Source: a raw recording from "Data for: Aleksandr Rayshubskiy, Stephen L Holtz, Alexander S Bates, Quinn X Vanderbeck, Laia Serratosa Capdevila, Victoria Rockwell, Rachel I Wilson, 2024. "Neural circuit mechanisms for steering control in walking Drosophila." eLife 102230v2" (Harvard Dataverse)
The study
The authors study neural circuits for steering in walking Drosophila. This collection holds 177 two-photon trials of the central complex, from four experimental and four control flies. Names suggest pump puffs (presumably ATP) were meant to activate P-EN1 neurons through P2X2; controls lack the P-EN1 driver. All of this is inferred.

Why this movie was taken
It is one trial of many, not chosen for its content. Experimental fly 23, trial 6: GCaMP6f in E-PG compass neurons and P2X2 in P-EN1 (inferred from the label); fly probably tethered on a ball, walking not shown. Top: green is channel 1 (inferred GCaMP6f), magenta the red detector (source unknown). Bottom: green dF/F of the same field, black-red-yellow-white for 0 to 2.8; F is each pixel's 20th percentile. 250 frames, 0.2421 s each, 0 to 60.5 s. Inferred puffs at 6.5, 15.0, 41.0 and 52.5 s; substance, dose and site unrecorded. Each frame averages 3 volumes of 16 planes, so depths overlap; smoothed, no motion correction, so brain movement can change dF/F. Neuropil unnamed (possibly ellipsoid body, oblique); orientation and scale unknown.

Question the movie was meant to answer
Does the green signal change over the trial, where, and does any change bear a relation in time to the inferred puffs?

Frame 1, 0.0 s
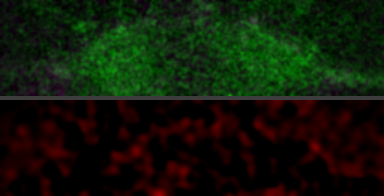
The E-PG compass neurons are near their resting calcium level, with no clear activity bump yet. Their presumed GCaMP6f signal fills two broad lobes of neuropil joined by a dimmer middle, with a thin process leaving the outer side of one lobe. This could be the ellipsoid body seen obliquely, though the summed depths leave that unsettled. The dF/F is low and patchy, as strong outside the lobes as within them, so it looks more like noise than firing; a weak bump could be hidden.

From other work, E-PG neurons tile the ellipsoid body in wedges, and recurrent excitation with broad inhibition confines activity to one bump that encodes heading. E-PG cells drive P-EN1 neurons in the protocerebral bridge. P-EN1 cells also receive turning signals and project back to the ellipsoid body one wedge over, so they push the bump round as the fly turns.

The experiment presumably puts P2X2, an ATP-gated cation channel that flies lack, into P-EN1. An ATP puff should depolarise those cells, which could excite E-PG neurons and shift or re-form the bump. The first inferred puff comes at 6.5 s, so this frame gives a pre-puff reference, though spontaneous turning could also move the bump.

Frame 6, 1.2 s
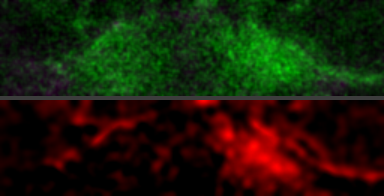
E-PG neurons serving the lobe that bears the thin process are becoming more active, and an activity bump is probably forming there. GCaMP6f is patchily raised in this lobe from 0.2 s, then climbs across its interior between 0.7 and 1.2 s to a dF/F of roughly 0.9, while the interior of the other lobe stays near baseline. GCaMP6f responds within a fraction of a second, so a climb this long suggests sustained or growing firing. One-sided activity fits the known ring circuit, in which active E-PG cells support their neighbours and suppress distant ones.

This happens over 5 s before the first inferred puff, so the puff cannot be the cause. A spontaneous turn or the start of walking could be, but behaviour is not shown.

The narrow streaks along both lobes' outer borders and the process are less secure, since slight brain movement shifts edges; the broad interior rise is harder to explain that way.

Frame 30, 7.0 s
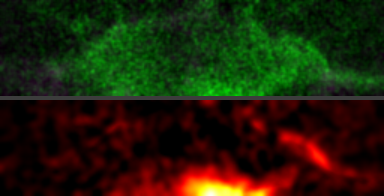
E-PG neurons in the dim middle between the lobes are now strongly active, about 0.5 s after the first inferred puff. GCaMP6f there was only weakly raised from 5.8 to 6.3 s, at a dF/F of about 0.3 to 0.6, but now reaches above 2, while the interior of the lobe bearing the thin process has dropped to near baseline. The weak early activity suggests that the bump was already leaving the lobe for the middle; P-EN1 neurons depolarised through P2X2 probably supplied the steep extra excitation that began by 6.8 s. A single puff cannot exclude a coincidental turn.

Before the puff, that lobe's activity faded by 3.2 to 4.1 s, returned at 5.1 s and was waning again at 6.1 s, so the earlier rise was a passing episode rather than sustained firing.

The brain as a whole stays almost still as the middle lights up, so displacement is a poor explanation. The same lobe's outer rim brightens too, as an arc that was already faintly visible in the same place. That is more like calcium rising in a labelled strand than the lobe bulging, and it may belong to the same active E-PG cells. The new signal abuts the field's edge, so its full extent is hidden.

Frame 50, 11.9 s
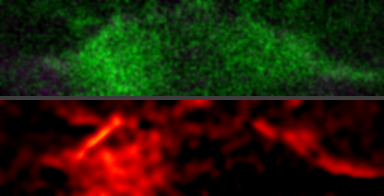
E-PG activity in the dim middle has died away, and by 11.9 s the neurons of the lobe without the thin process have become active instead. The middle falls from above 2 to about 1 by 7.8 s and is weak at 8.7 s. It partly recovers to roughly 1.4 at 9.5 s, with weak activity spreading into the base and interior of the process-bearing lobe, holds near 1 to 10.9 s and reaches baseline by 11.4 s. The other lobe's interior then brightens within about 0.5 s to a dF/F near 1, while the middle and opposite lobe's interior stay low.

This suggests that the bump changed position, probably through a turn or competition within the ring; no intermediate position is resolved. It comes over 5 s after the first inferred puff and 3 s before the next, so a direct puff effect is unlikely.

Streaks along both lobes' outer borders come and go together as the whole brain shifts toward the top of the lobes, most strongly from 8.2 to 9.2 s. The middle was weak when the shift was greatest, and its weak signal persists after allowing for the shift, so simple displacement is a poorer explanation, though movement in depth remains possible.

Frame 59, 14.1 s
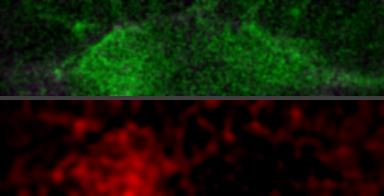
E-PG neurons in the lobe without the thin process carried the bump through a brief peak, and it then weakened in place. GCaMP6f across this lobe's interior climbs to a dF/F of roughly 1.5 by 12.1 to 12.6 s, falls to about half that by 13.1 s, and lingers near 0.5 to 14.1 s. GCaMP6f clears calcium within a few tenths of a second, so firing probably dropped sharply around 12.6 to 13.1 s, then continued at a low rate.

The middle and the opposite lobe's interior stay near baseline, so no other position visibly takes over, although the field's edge may hide some neurons. In other work the bump shrinks when a fly slows or stops turning, which could explain this.

The outer-border streaks outlast the interior's steep fall, then fade by 14.1 s while weak interior signal remains. This dissociation favours real calcium over displacement. The ring thus approaches the 15.0 s puff with a weak bump in this lobe.

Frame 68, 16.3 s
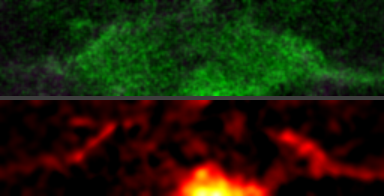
E-PG neurons in the middle have captured the bump again after the second inferred puff. Activity in the lobe without the thin process faded through 15.1 s. GCaMP6f in the middle first rises at 15.3 s, about 0.3 s after the puff. It reaches a dF/F of roughly 1.7 by 15.6 s and passes 2 by 16.0 to 16.3 s, spreading slightly toward the process-bearing lobe while both lobes' interiors stay low.

The first puff was followed by activity in the same place at a similar delay, although the preceding activity was then in the opposite lobe. A common destination from different starting points suggests that the puff sets the bump's position, as would happen if it depolarised a local group of P-EN1 cells that excite these E-PG neurons. In other work, activating P-EN neurons reliably raised calcium in E-PG neurons (PMC5440168). Two coincidental turns now seem less likely.

The brain hardly moves while the middle brightens, and a small shift with outer-border streaks follows only at 16.0 s, which weakens movement as the cause. The response still meets the field's edge, so its full extent is hidden.

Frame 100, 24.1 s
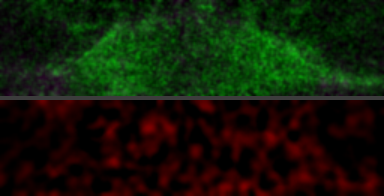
The E-PG activity evoked around the second puff swings to one side and back before it runs down, and the visible ring has returned close to rest. From 16.7 to 17.2 s the middle weakens while the base and lower interior of the lobe without the thin process rise to a dF/F of about 1.6. By 17.9 to 18.2 s that lobe is quiet again and the middle is back near 1.9. Activity then extends toward the base of the process-bearing lobe as it falls to about 1 at 19.0 s, and it is near baseline by 20.2 s. The spread runs continuously along the ring's base at 16.7 s, so this looks like a bump carried out and back, probably by a turn and counter-turn or by competition between lingering P-EN1 drive and the fly's own heading signals.

The decline outlasts GCaMP6f's own decay, so some E-PG neurons probably kept firing, sustained by lingering ATP or recurrent excitation. The first response also faded within about 5 s of its puff, so neither left a lasting bump here. From 20.2 to 24.1 s the lobes carry little more than background, apart from a faint rise of about 0.3 in the base of the lobe without the process until about 22.5 s. The bump may have shrunk in a quiet fly or moved to neurons beyond the field's edge.

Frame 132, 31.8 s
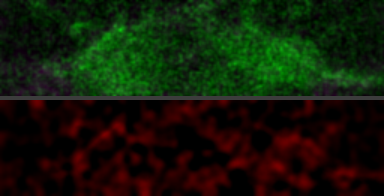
E-PG neurons become weakly active again without a puff, and the bump probably wanders along the visible base of the ring before fading. GCaMP6f at the base of the middle reaches a dF/F of about 1 at 27.5 to 27.7 s and is falling by 27.9 s. Weak activity is in the base of the opposite lobe, the one without the process, at 28.9 to 29.2 s and back at the middle's base by 30.6 s, at only about 0.6 to 0.9, and by 31.8 s it is near baseline. This would fit a fly making small turns, although the path between positions is unresolved.

The middle can therefore be active more than 10 s after a puff, so its location alone does not mark a puff effect. The stronger argument is the abrupt, repeated rise above 2 soon after each puff.

The whole brain jolts during this period, toward the top of the lobes near 27 s and 29.5 s and the opposite way at 28.9 s. The bright streaks along both lobes' outer borders and the process at those times reflect that movement rather than firing. The middle's rise at 27.7 s remains when the movement is allowed for.

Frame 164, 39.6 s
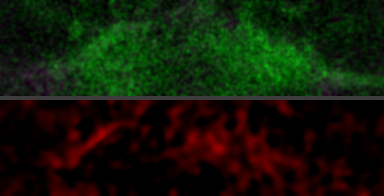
E-PG neurons in the lobe without the thin process become modestly active again, with no puff for over 15 s. GCaMP6f rises along this lobe's base at 33.0 s, reaches higher into its inner half by 34.5 s and again fills the lower interior at 35.7 s. It stays at a dF/F of only about 0.6 to 0.9, then fades by 36.9 s. The opposite lobe's interior remains low, so this is probably a weak bump held for about 3 s, perhaps during slow or little turning.

By 38.4 s this lobe's interior is at or below its baseline while its outer border forms a sharp streak. That pairing suggests that the brain shifted, although inhibition from activity elsewhere could also quieten the interior.

At 39.6 s weak activity, about 0.5 to 0.8, appears in the upper middle and inner flank of the process-bearing lobe, and may be a new bump. The middle's base, where both puff responses appeared, is quiet 1.4 s before the third inferred puff.

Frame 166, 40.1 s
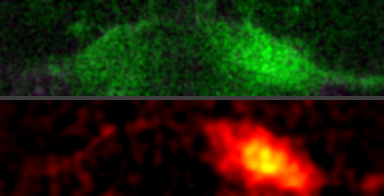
E-PG neurons in the process-bearing lobe now fire strongly, forming the clearest spontaneous bump so far. GCaMP6f across this lobe's interior jumps from a dF/F of at most about 0.8 at 39.6 s to roughly 1.5 by 39.8 s and nearly 2 by 40.1 s, spreading along the lobe toward its inner flank and the base of the process. The opposite lobe's interior stays near baseline, as ring inhibition would predict. The weak activity at 39.6 s may have been this bump's beginning, sharpened by recurrent excitation. In other work the bump grows as flies turn faster, so a sudden turn is a likely trigger.

The raw signal brightens through the interior with little change in the lobe's outline, so movement explains it poorly.

This comes 0.9 s before the third inferred puff, so unless that time is wrong, the puff is not the cause. It also weakens my earlier argument: an abrupt rise to nearly 2 is not specific to puffs, which leaves their repeated timing and location as the better evidence.

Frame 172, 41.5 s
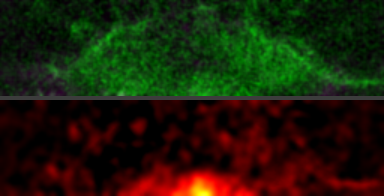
E-PG activity has switched from the process-bearing lobe to the base of the middle, about 0.5 s after the third inferred puff. The spontaneous bump peaked at a dF/F of about 2.5 at 40.6 to 40.8 s, was falling by 41.1 s, and was near baseline by 41.5 s. That fall is nearly as fast as GCaMP6f clears calcium, so these neurons probably almost stopped firing. The middle's base shows only a weak trace at 41.3 s, then reaches roughly 2, with a weaker flank toward the lobe without the process.

The old bump fades in place with no resolved slide, which fits competition: P-EN1 drive probably excites a new site while inhibition silences the old one. Its fall begins before the middle visibly rises, so it may have been ending already, or early activity lay beyond the field's edge.

Three puffs have now been followed by activity here, this time against a strong bump, strengthening the puff explanation. Both lobes' borders sharpen by 41.5 s, so some tissue shift remains possible.

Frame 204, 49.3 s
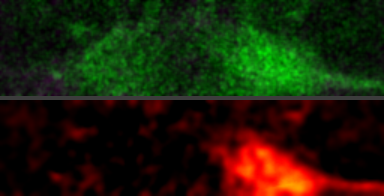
The evoked E-PG activity first spreads along the ring's base, then gives way to a weak bump in one lobe and, by 49.3 s, a strong bump in the other. GCaMP6f in the middle peaks at a dF/F of about 2.6 at 42.0 s and then fades, while the weaker flank toward the base of the process-bearing lobe lasts longer, so that by 42.8 to 43.2 s the activity is broad and reaches that lobe. The second response also ended on this side, but only after swinging to the other. The middle keeps a share of the activity throughout, so faster fading there explains this spread at least as well as P-EN1 drive displacing the bump.

Activity falls to about 1 by 44.2 s and appears weakly in the base of the lobe without the process at 45.4 s. It fills that lobe's lower interior by 46.4 to 46.7 s and is near baseline by 48.1 s. The process-bearing lobe then reaches about 1.7 at 49.3 s while its opposite stays quiet, consistent with ring competition. This is 8 s after the third puff and 3 s before the next, so a turn is likelier than a direct puff effect.

The process brightens a little with its lobe, even when brain movement is allowed for, so it probably carries active E-PG neurites.

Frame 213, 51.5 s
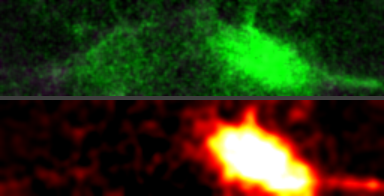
E-PG neurons in the process-bearing lobe fall nearly silent, then fire in the strongest burst so far, just over 1 s before the fourth inferred puff. GCaMP6f there declines from a dF/F of about 1.7 at 49.3 s to roughly 0.5 by 50.1 s, and remains low and patchy through 51.0 s. It reaches about 1.7 at 51.3 s, and by 51.5 s most of the lobe exceeds the 2.8 display limit, so the true peak is unknown. A short spur on its upper edge and the thin process brighten too, perhaps as active E-PG neurites. The opposite lobe and the middle's base stay low, as ring inhibition would predict, and the broad interior rise is far too large for movement alone.

A fast turn could have re-formed the bump here. However, a strong bump in this lobe also began just over 1 s before the third puff, and a weaker one peaked about 1.5 s before the first. In another trial of this fly the same lobe fires from about 1.5 s before both logged puffs, so coincidence is unlikely. Late puff times are not a good explanation, because in two other flies with the P-EN1 driver activity rises only at or just after the logged pulses. Perhaps puffs were given in a particular behavioural or heading state, or something else in the protocol precedes them.

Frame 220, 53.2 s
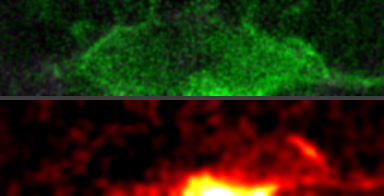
E-PG activity switches again from the process-bearing lobe to the base of the middle, about 0.5 s after the fourth inferred puff. The lobe's bump stays above the display limit to 52.0 s and eases to a dF/F of roughly 2 by 52.7 s. It then collapses to about 0.8 at 53.0 s and 0.4 by 53.2 s, about as fast as GCaMP6f can report silencing. The middle's base reaches about 1.7 at 53.0 s and exceeds 2.8 at 53.2 s, so the two sites briefly overlap without a resolved slide between them. This fits P-EN1 drive exciting a new site while ring inhibition quenches even the strongest bump.

All four puffs are now followed by this activity at a similar delay, which makes late puff times an unlikely explanation for the earlier bumps.

The lobe's outer rim lights up at 53.2 s, as after the first puff. It brightens in place, where a faint strand already lay, and nearby landmarks do not move, so it probably reports calcium in neurites that belong to the middle's E-PG cells rather than puff pressure pushing tissue. The middle's low baseline and hidden edge could still exaggerate its rise.

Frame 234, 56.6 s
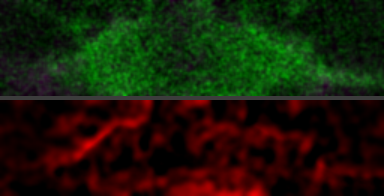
E-PG activity evoked around the fourth inferred puff peaks at the base of the middle and runs down within about 4 s of the puff, while its flank toward the process-bearing lobe fades more slowly. GCaMP6f in the middle still exceeds the 2.8 display limit at 53.7 s and has dropped to about 1 by 54.4 s. From then until 54.9 s the base of the process-bearing lobe looks stronger than the middle, at roughly 1.7. However, the whole brain shifts at this time and carries part of the middle out of the field. When that is allowed for, the middle remains the strongest site until about 55.2 s, so the bump probably did not travel. Activity is weak by 55.4 s, and only about 0.7 to 1.0 remains in the middle's base at 56.1 to 56.6 s. The pre-puff bump in the lobe's upper interior does not return.

A broad response centred on one place would be expected if P-EN1 cells excite a fixed group of E-PG neurons and the less strongly driven edge has less far to fall than the saturated centre.

The lobe's outer rim is brightest at 53.7 to 53.9 s and dims in step with the middle, about one frame behind it, which again suggests active neurites of the same cells rather than tissue pushed by the puff.

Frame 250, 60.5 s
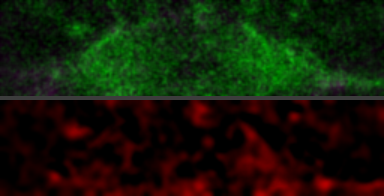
E-PG neurons end the trial with weak, short-lived activity that settles in neither lobe, 4 to 8 s after the fourth inferred puff. As the evoked remnant at the middle's base disappears, by 57.3 s, GCaMP6f rises briefly to a dF/F of about 0.8 in the interior of the process-bearing lobe at 57.1 s. At 57.6 to 57.8 s it reaches 0.7 to 0.8 in the base of the lobe without the process, with a weaker patch in the upper middle and inner flank of the opposite lobe. Two sites together fit a single bump poorly, although summed depths or calcium left from a recent jump could produce this. The lobe without the process dims by 58.6 s, brightens most at 59.0 to 59.3 s, to about 0.9, and is near baseline by 59.8 s; only a faint patch in the opposite lobe remains at 60.5 s. Small turns in a fairly quiet fly could explain this.

Overall, E-PG activity also changes spontaneously, but all four puffs precede a strong rise at the middle's base within about 0.6 s, with little whole-brain movement as it begins. In one trial of a fly lacking the P-EN1 driver, seven puffs are followed by no consistent site of activity. Together these support P-EN1 drive.

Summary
E-PG neurons are thought to form a ring in which local excitation and broad inhibition sustain one activity bump; P-EN1 neurons move it as the fly turns. The presumed GCaMP6f signal starts near rest at 0.0 s. Activity then rises in the process-bearing lobe by 1.2 s, in the other lobe from 11.9 to 14.1 s, and weakly along the visible base from 27.5 to 30.6 s. Stronger bumps occupy the process-bearing lobe at 40.1, 49.3 and 51.5 s, all without a preceding puff close enough to explain them easily. About 0.3 to 0.5 s after each inferred puff (by 6.8, 15.3 to 15.6, 41.5 and 53.0 s), E-PG neurons at the middle's base start to fire strongly, whichever lobe was active before. Each response fades within about 5 s; the second swings into the lobe without the process at 17 s and back first. The trial ends with weak, patchy activity. P-EN1 cells, depolarised through P2X2, probably excite these E-PG neurons and recruit inhibition elsewhere; turns probably explain many of the remaining bumps, but behaviour is not shown.

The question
Largely answered. The green signal clearly changes, in both lobes and in the middle between them. All four inferred puffs are followed at a similar delay by a rise to a dF/F of about 2 or more at the middle's base (7.0, 16.0 to 16.3, 41.5 and 53.2 s). The brain moves little as these rises begin, and they remain when its movement is allowed for. Large changes also occur without a recent puff (40.1, 49.3, 51.5 s), so the repeated place and delay, rather than size, link activity to the puffs. Three other trials with the P-EN1 driver, from this and two more flies, also show activity at a fixed place after each of 12 puffs. One control trial without the driver shows no consistent site after seven. This supports P-EN1 as the cause without proving it: one control trial is a small sample, puff times are inferred and puff sites unrecorded, the response meets the field's edge, and a low baseline exaggerates dF/F there.

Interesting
First, the process-bearing lobe falls to near baseline as the middle activates (41.1 to 41.5 s and 52.7 to 53.2 s), with no resolved slide. This could be a competitive jump of the bump. I am fairly sure of the switch, less of the mechanism; faster imaging of the whole ring, with inhibitory ring neurons silenced, would test it.

Second, that lobe's strong bumps start just over 1 s before the third and fourth puffs, and before both puffs in another trial of this fly. Chance is an unlikely explanation. Puffs may have been given in a particular behavioural or heading state, or something in the protocol may precede them. Confidence in the pattern is moderate, in any cause low; ball rotation and the puff trigger record would test it.

Third, thin structures report activity too. The process brightens with its lobe, most at 51.5 to 52.7 s, and the lobe's outer rim brightens in place with the middle after every puff. Both may be E-PG neurites. Confidence is moderate that this is calcium rather than movement, low on identity; single planes and sparse labelling would test it.

